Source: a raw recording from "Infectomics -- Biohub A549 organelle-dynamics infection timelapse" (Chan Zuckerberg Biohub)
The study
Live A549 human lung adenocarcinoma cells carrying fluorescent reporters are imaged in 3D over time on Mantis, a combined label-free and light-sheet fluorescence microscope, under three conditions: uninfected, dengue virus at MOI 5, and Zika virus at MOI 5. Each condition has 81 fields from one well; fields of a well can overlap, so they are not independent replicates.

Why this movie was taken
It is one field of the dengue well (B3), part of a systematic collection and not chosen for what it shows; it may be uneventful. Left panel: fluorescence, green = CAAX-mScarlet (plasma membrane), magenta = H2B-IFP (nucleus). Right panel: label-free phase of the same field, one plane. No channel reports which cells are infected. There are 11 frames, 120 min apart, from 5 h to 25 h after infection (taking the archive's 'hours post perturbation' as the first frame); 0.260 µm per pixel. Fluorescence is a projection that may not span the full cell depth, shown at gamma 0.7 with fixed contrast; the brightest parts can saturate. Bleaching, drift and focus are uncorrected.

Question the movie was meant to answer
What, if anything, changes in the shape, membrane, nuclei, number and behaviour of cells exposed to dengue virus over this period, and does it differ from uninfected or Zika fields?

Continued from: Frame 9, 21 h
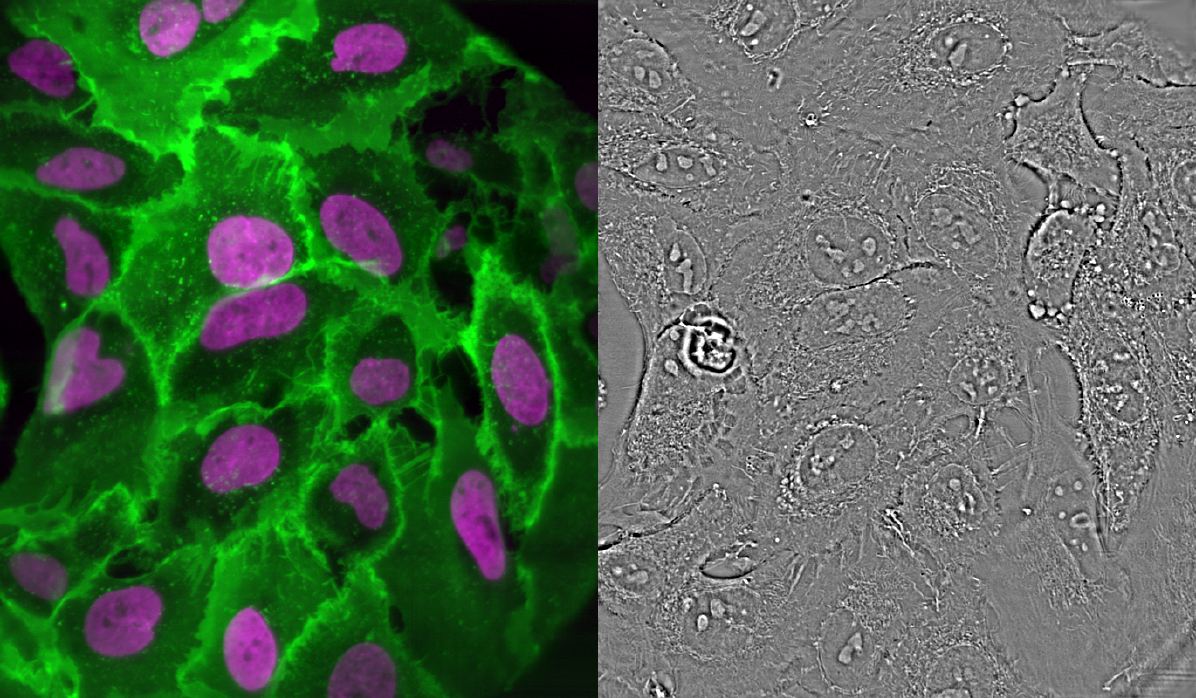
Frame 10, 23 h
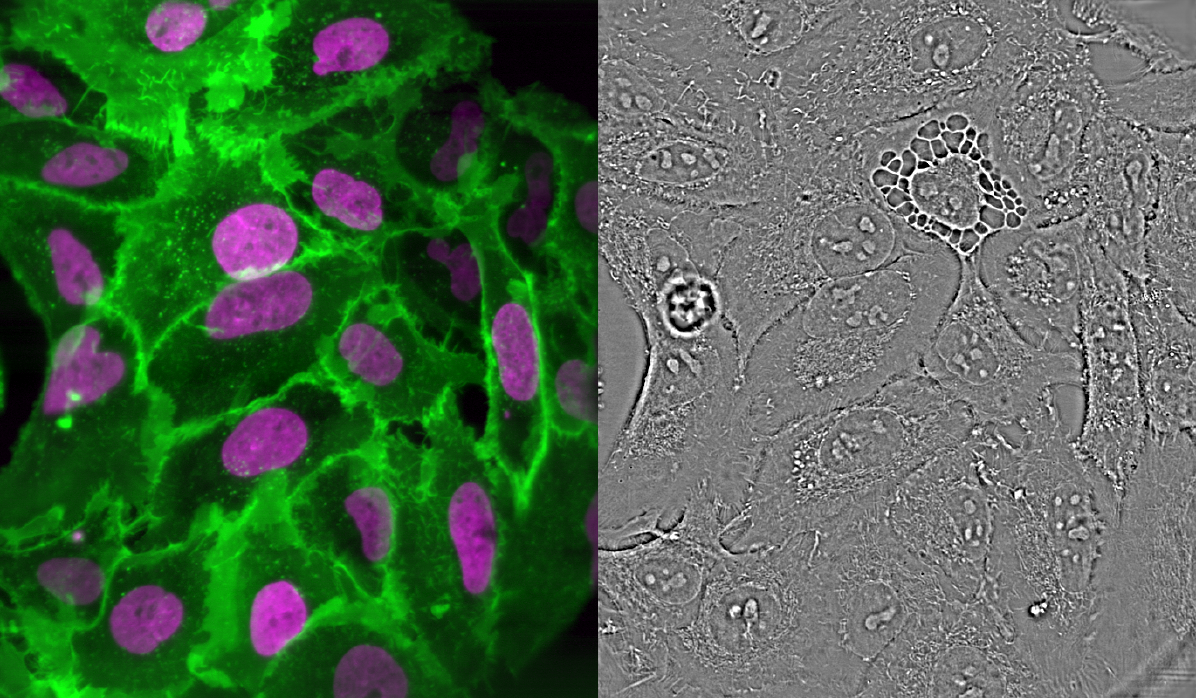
One cell has begun massive cytoplasmic vacuolation, the most abrupt change in a living cell so far. The cell up and to the right of the central pair had granular, vacuole-free cytoplasm at 21 h. Phase now shows clear, tightly packed vacuoles up to about 6 µm wide ringing its nucleus, which has shrunk in outline from about 310 to 220 µm² and creased. Its total H2B has fallen only slightly and it is neither condensed nor fragmented, so this does not look like classical apoptosis. Zika is known to swell ER into vacuoles in a paraptosis-like death (PMC6971992); dengue might do something similar. Swollen macropinosomes or endolysosomes, or other stress, remain possible. CAAX does not clearly outline each vacuole, which only weakly argues against plasma-membrane origin. Infection of this cell is unproven.

Both presumed daughter pairs have respread. The dim pair has lost its marginal blebs, and its nuclei have enlarged into lobed shapes, favouring postmitotic recovery over damage. The gaps around them have largely closed. The refractile apoptotic remnant has rounded up again at the upper margin of the indented-nucleus cell, and bright CAAX bodies have appeared over that cell, possibly fragments it has taken up or that adhere to it. Vacuolation is isolated to the one cell.

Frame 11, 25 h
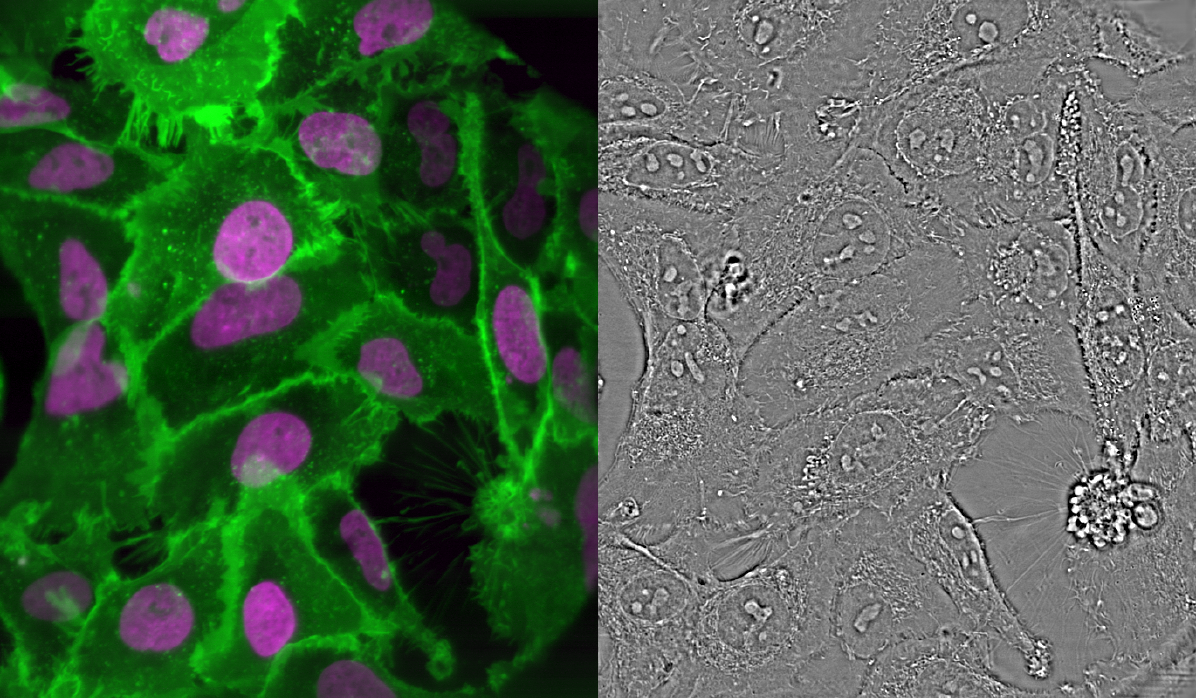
A second cell has probably died by apoptosis. At 23 h, the spread cell at the lower right had an intact, elongated nucleus. Near its old position there is now a compact cluster of refractile blebs with faint, small H2B bodies, suggesting nuclear fragmentation during actomyosin contraction. CAAX-marked retraction fibres radiate from it across newly exposed substrate, so the cell shrank while still anchored. The neighbour bordering the gap has narrowed, its nucleus now slender, probably because lost contacts altered its tension.

The vacuolated cell has probably recovered. A nucleus about 15 µm from its old position has nearly the same total H2B, is again smooth and large at about 290 µm², and lies in vacuole-free granular cytoplasm; no other nucleus nearby is left unaccounted for. Recovery within two hours argues against a paraptosis-like death and suits reversible swelling of macropinosomes or endolysosomes better, though no marker identifies the compartment. It was not the cell that died.

The earlier apoptotic remnant is breaking up but still holds a compact H2B body, which supports its nuclear origin. Two probable deaths alongside continued spreading and divisions do not establish dengue cytopathology without infection markers and uninfected fields.

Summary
These A549 cells behave as a loose epithelial sheet in which adhesion, migration, division and death together set coverage. Cells extend broad fronts, squeeze past neighbours and leave CAAX-marked retraction fibres as their rears detach; nuclei bend during this movement and often recover. From 5 to 9 h the cells mainly migrated and exchanged contacts. One probable division appeared by 11 h, and the daughters flattened by 13–15 h. At 15 h a bleb cluster with small H2B bodies indicated a probable apoptotic death, and neighbours largely closed the resulting gap by 17 h. By 21 h two further pairs had probably divided, one supported by conserved total H2B; both had respread at 23 h. One cell was massively vacuolated at 23 h and had probably recovered at 25 h. A second probable apoptosis, anchored by radiating fibres, opened a gap at 25 h. Visible nuclei rose from roughly 16 to 24, but migration across the field edges contributes to that count. H2B dimmed throughout, as in the other fields examined, so it probably reflects bleaching.

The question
Shape, contacts and nuclear form changed throughout, but mostly reversibly, as in ordinary migration (5, 11 and 15 h). Some cells probably divided (11 and 21 h), and two probably died (15 and 25 h), while most remained spread with uncondensed nuclei at 25 h. The movie therefore shows no field-wide cytopathology by 25 h.

Comparison is limited to three uninfected fields, one Zika field and one more dengue field, one well per condition. The uninfected cells also migrated, carried lobed nuclei and divided, and isolated blebbed or fragmenting cells appeared there too (7 and 25 h), so the two deaths here need no viral cause. The second dengue field looked worse, with several bleb clusters and opened gaps at 23–25 h, which is suggestive of late killing but unreplicated. The Zika field still had mitotic figures at 21–25 h, and one of its cells was ringed by clear compartments over that period; no comparable ring was seen in the uninfected fields. No channel identifies infected cells and divisions were inferred across two-hour gaps, so infection, slower growth or modest killing are not excluded, and neither the deaths nor the vacuolation can be attributed to dengue.

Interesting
1. Apoptotic material may be handled by a neighbour. The 15 h cluster lay over a healthy cell; a compact remnant stayed at that cell's margin to 23 h, when bright CAAX bodies also appeared over the cell, and at 25 h it was smaller but still held an H2B body. This could be efferocytosis, which airway epithelial cells can perform (PMC7448217), or simple adhesion and fragmentation. Confidence is low; 3D stacks with a pH-sensitive dye and a phosphatidylserine label would distinguish them.

2. The dim-H2B cells have unusual nuclei. One was lobed at 11 h, its presumed daughters were again lobed or waisted by 23 h, and another dim nucleus nearby is waisted too. A shared lineage with a weak lamina or abnormal chromosome content is possible, as is mechanical squeezing. Confidence is moderate for shape, low for inheritance; track lineages at 5–10 min, then stain lamins and count chromosomes.

3. Massive vacuolation at 23 h may be reversible within two hours, unlike the fatal ER vacuolation described for Zika (PMC6971992). It could reflect endolysosomal, macropinocytic or ER swelling. Confidence is moderate that the same cell recovered, because its total H2B matches, and low for the compartment; use faster imaging with ER, LAMP1 and dextran markers, then stain viral NS3 or dsRNA, in all three conditions.

